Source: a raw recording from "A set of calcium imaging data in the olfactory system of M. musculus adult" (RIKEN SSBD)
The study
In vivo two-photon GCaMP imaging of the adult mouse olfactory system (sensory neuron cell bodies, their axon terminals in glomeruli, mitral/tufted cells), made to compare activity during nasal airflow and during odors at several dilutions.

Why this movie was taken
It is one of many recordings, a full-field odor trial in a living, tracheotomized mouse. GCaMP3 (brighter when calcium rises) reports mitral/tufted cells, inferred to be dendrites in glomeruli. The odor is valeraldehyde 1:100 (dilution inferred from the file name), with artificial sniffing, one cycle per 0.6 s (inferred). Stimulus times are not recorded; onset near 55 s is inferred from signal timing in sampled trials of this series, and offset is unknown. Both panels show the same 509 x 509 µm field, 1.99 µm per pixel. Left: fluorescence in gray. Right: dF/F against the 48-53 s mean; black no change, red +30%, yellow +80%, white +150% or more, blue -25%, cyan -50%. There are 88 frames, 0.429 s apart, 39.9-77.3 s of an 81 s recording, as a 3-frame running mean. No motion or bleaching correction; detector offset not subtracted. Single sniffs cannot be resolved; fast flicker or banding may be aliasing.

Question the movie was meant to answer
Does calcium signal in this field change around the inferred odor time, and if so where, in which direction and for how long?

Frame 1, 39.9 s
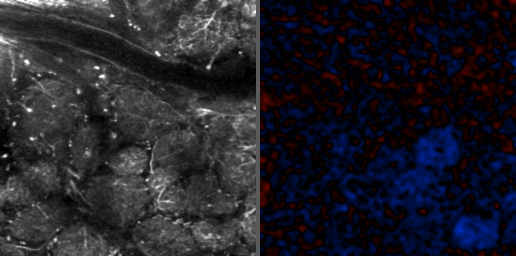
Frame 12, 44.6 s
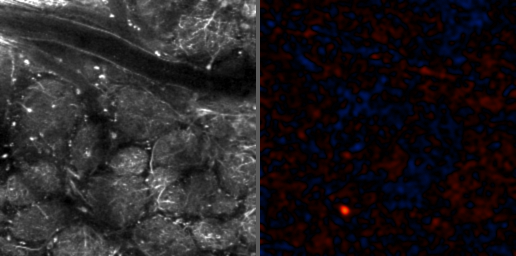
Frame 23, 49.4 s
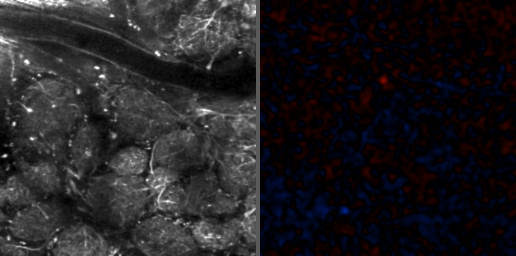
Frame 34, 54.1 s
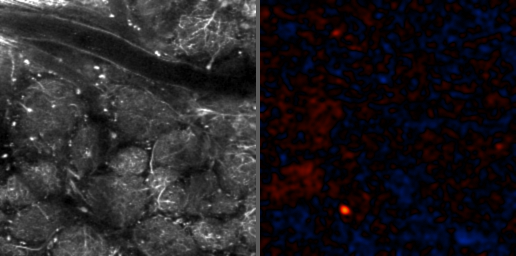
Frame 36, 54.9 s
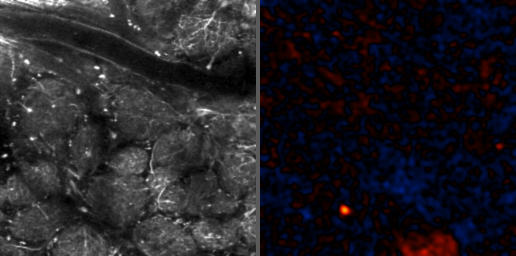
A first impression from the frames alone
The tufts that dip together before odor are the same ones that are later suppressed. Seen: at 39.9 s, about 15 s before inferred odor, two whole tufts and the neuropil between them are about 10% dim. By position these are the oval tuft, the small field-edge tuft and, roughly, the wedge. The same three later go clearly below reference: wedge and small tuft from about 58 s, oval after 67 s. The small tuft and the tissue around the wedge dip weakly again near 53.7 s, as does the field-edge glomerulus below the large central one, which also falls below reference after about 69 s. The notes described the early dip and the late suppression but did not link them. Inference: these tufts may share high airflow-driven activity, so any loss of input or burst of inhibition shows there first, or they may share an inhibitory network. Alternatively, high baseline calcium may simply make any dip easier to detect.

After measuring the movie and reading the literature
Three odor-darkened tufts first pulsed with sniffs
The "early dip" is best read as one moment of a sniff-timed flicker that the movie's smoothing normally hides; three of the four tufts that flicker most are later strongly darkened and lose most of that flicker, in all three trials of this one field, but the fourth can darken briefly and keep it.

The missing tests come first: no sniff trace, airflow pause, axon imaging, second field or second odor was available. Cause is untested, and everything below concerns one field in three trials.

Both halves of the reader's link are in the pixels: three tufts are 10-15% dim at frame 1 and 28-44% dim late. The early half is largely an averaging effect on a real signal. Frame 1 averages two frames, the rest three, in 3 of 3 movies. Three frames span 1.29 s, close to two 0.6 s sniffs, and nearly cancel sniff-locked signals; the clip edge does not. With the running mean undone, a rhythm appears at the predicted alias in 3 of 3 movies, 12-18% in oval, wedge, small and bright oval, and at most 4% in arch and top tuft. The edge cannot have created it, because it is fitted from interior frames, and noise alone would give about 1%. In main, however, frame 1 is the deepest of 34 baseline two-frame means in oval and small, the sinusoid under-predicts it, and the three tufts share somewhat more slow covariance than other pairs in every movie. A small shared slow dip is not excluded. Resting brightness does not explain the dip, and the 53.7 s dip does not repeat as a joint event.

The late half is the more interesting. Among the four most rhythmic tufts, three darken strongly and lastingly, and those three lose at least 60% of their rhythm in all three trials, even per unit of local brightness; the bright oval keeps 78-101%. Wedge and small darken from frames 42-43 and are nearly flat by about frame 49; oval is excited first, darkens from frames 66-70 and loses rhythm around then.

The rule has limits. The bright oval dims by up to 18-25% in two trials while largely keeping rhythm, the oval in main is dark before its rhythm goes, and in Valeraldehyde_6 it partly regains rhythm while dark. Rhythm strength does not significantly predict suppression over 18 regions. Change in rhythm tracks darkening with all regions, but without the three tufts the relation holds in only 1 of 3 movies after normalisation. ROIs drawn from rhythm alone isolate small every time, oval once, wedge never.

I infer that airflow-driven activity supplies much of the calcium these three tufts lose. Whether input fades or inhibition silences output is unknown. The nearest opened paper, PMC13116878, already proposes that airflow-fed basal activity allows graded decreases. What may be new is the loss of sniff rhythm with lasting suppression, tuft by tuft. The likely source paper could not be read.

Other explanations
1. Shared inhibitory network or brief input loss at 39.9 s: about 8%. For: frame 1 is extreme in main, and slow pre-odor correlation is higher within the three tufts than between them and five others in 3 of 3 movies (0.55 vs 0.25, 0.44 vs 0.35, 0.50 vs 0.40; my earlier statement to the contrary was wrong). Against: no joint dip of this kind at frame 1 in the other two movies; wedge also correlates 0.74-0.77 with bright oval in two.
2. High resting brightness makes dips detectable: about 2%. F0 vs frame-1 dip rho -0.02/-0.08/-0.22; vs late suppression 0.01/-0.12/-0.19. Bright top tuft has no rhythm.
3. Motion, focus, laser flicker: about 2%. Small shifts, neighbours lack the rhythm; the vessel rim in the amplitude maps may be motion or blood flow.
4. Dim tissue has less to modulate: does not suffice; loss remains after normalising to local brightness.
5. Strong rhythm predicts suppression in general: not established. Amplitude vs late dF/F rho -0.19/-0.30/-0.37, n=18, none significant; 58% of high-rhythm pixels are suppressed.
6. Rhythm loss and darkening as a graded rule in all tufts: not established. Rho is 0.70/0.79/0.80 with all 18 ROIs, but with the three removed and local normalisation 0.35/0.58/0.41, significant in 1 of 3 movies.

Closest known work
Nearest: PMC13116878 (opened): stable unequal basal activity of glomeruli, partly airflow driven, said to permit graded decreases to odor. Same idea; differs in awake Twitch-2B imaging, and the passages read do not follow sniff rhythm through suppression. Left as possibly new: in three tufts of one field, lasting suppression comes with loss of most sniff rhythm, at different times.
PMC7378796 (opened): baseline sniff-locking of receptor terminals and mitral/tufted cells, plus inhibitory odor responses; passages read do not tie loss of locking to glomerular suppression.
PMC3578271 (opened): inhibited juxtaglomerular cells fire at rest, but background rates overlap with excited cells, so rate alone does not set the sign. Agrees with the bright oval; other cell type.
PMC11908152 (opened): suppressed and non-monotonic M/T glomeruli explained by inhibition; no sniff-rhythm measure in passages read.
PMC3610170 (opened): respiration modulates M/T GCaMP2 signal in clean air; wide-field.
PMC3027679 (opened): airflow-related and suppressive-synchronised patterns in rat M/T units.
Iwata 2017: not openable.

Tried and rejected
Bulk motion, focus, duplicate frames. Resting brightness. 53.7 s dip as a repeat of 39.9 s. Rhythm amplitude as a general predictor over ROIs. Pixel-grid p values, because neighbours are not independent. Held-out prediction as a frequency-specific test. Independent ROIs cut from the rhythm map alone and tested in another movie: small separates in 3 of 3 (late -48/-49/-44, rhythm 13 to 0.2-1.1%) but oval in only 1 of 3 (-31%, 15.9 to 6.1) and wedge in 0 of 3, since it merges with bright oval. Wedge and small ROIs in all other numbers were drawn using the suppression map, so the 93% pixel overlap is descriptive. My first draft's "never-suppressed" bright oval and "no stronger slow correlation" were wrong and are withdrawn.

